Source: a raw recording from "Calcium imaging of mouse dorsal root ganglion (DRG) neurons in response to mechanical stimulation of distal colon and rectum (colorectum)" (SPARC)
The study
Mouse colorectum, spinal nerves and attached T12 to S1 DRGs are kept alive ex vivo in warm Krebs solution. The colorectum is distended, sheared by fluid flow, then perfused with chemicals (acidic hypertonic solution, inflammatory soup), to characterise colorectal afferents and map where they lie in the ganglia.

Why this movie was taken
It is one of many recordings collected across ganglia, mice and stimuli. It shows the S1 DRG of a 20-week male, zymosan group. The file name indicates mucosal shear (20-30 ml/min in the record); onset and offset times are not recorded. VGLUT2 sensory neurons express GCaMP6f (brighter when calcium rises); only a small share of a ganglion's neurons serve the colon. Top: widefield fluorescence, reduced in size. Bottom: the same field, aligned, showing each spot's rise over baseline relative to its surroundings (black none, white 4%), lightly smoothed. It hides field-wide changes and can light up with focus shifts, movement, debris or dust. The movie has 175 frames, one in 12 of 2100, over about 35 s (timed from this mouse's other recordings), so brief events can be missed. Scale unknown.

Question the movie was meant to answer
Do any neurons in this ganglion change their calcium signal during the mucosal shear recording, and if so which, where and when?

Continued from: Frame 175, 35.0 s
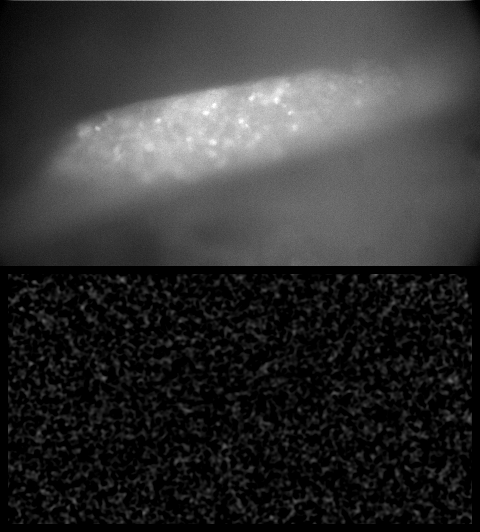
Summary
The S1 ganglion houses sensory neurons whose endings lie in the colon and other sacral targets. Shear should open mechanically gated channels in colonic endings; spikes reaching the soma then let calcium in, and GCaMP6f brightens. Pumps and exchangers clear that calcium when firing slows.

Nearly all of the ganglion stayed at rest. One probable neuron, at the end where somata thin out into nerve or root, gave a brief rise near 1 s and then three calcium events: about 1.6 to 4.0 s, 4.6 to 5.4 s and 6.3 to 9.0 s, peaking at about 6 to 7%, 4% and 6% above its surroundings. The last dipped and climbed again, as a train followed by a further burst could do. It then stayed silent for about 26 s. A second, weaker neuron, mid-ganglion toward the lower margin, rose from about 13.3 s and held 2 to 3% until 17.5 s. The thin crescents and partial ring mid-ganglion are probably dust on the optics: they switch edge when the tissue shifts, occur over empty bath too, and recur in other recordings of this ganglion. Spots drifting along the upper edge from about 16 s, and patches crossing the ganglion at 5.4 and 18.5 s, were drifting particles or their shadows.

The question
The movie answers this partly. One neuron at the tapering end very probably changed its calcium signal: strongly at 2.6 to 3.2 s, again at 4.6 to 4.8 s, and for longest at 6.4 to 8.6 s. Its return to one site, steady position and focus, and dark neighbours support a real cell, and its return to baseline about 0.6 to 1 s after each peak is close to the 1 to 2 s usual in this type of preparation [PMC6513768]. A second neuron near the lower margin probably did so too, clearest from 14.3 to 17.5 s; in another shear recording of this ganglion the same place in the tissue shows a compact rise of about 5%. Frames at 12.9, 21.7 and 35.0 s show no filled soma. Whether shear caused either change is not answered, because flow times and the neurons' targets are unknown. Weak or brief responses elsewhere could have been missed.

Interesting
1. The tapering-end neuron was active in separate, unequal episodes and then fell silent. It showed no comparable rise in a recording of the same ganglion at matching focus, probably during distension. In earlier work, mucosal afferents, about a fifth of S1 colorectal afferents, answered luminal shear but not distension [PMC6513768], which would fit; so would spontaneous bursting, perhaps promoted by zymosan. I am fairly confident of the pattern, not its cause. Repeated timed shear, no-flow recordings and untreated mice would separate these.

2. The lower-margin neuron rose slowly to a plateau in two separate shear recordings, unlike the jagged events at the tapering end. A slowly adapting ending firing steadily could do this, as could slow spontaneous activity; I am moderately confident of the repeat, and not of the cause. Full-rate traces aligned to flow onset, and a calcium-insensitive reference dye, would test it.

3. The brightest somata stayed bright without detectable transients. They may express more indicator, hold high resting calcium or be damaged. I am confident of their steadiness, not its meaning. Nerve stimulation or high potassium would show whether they can respond, a viability dye would reveal damage, and colonic retrograde tracing would show which serve the colon.

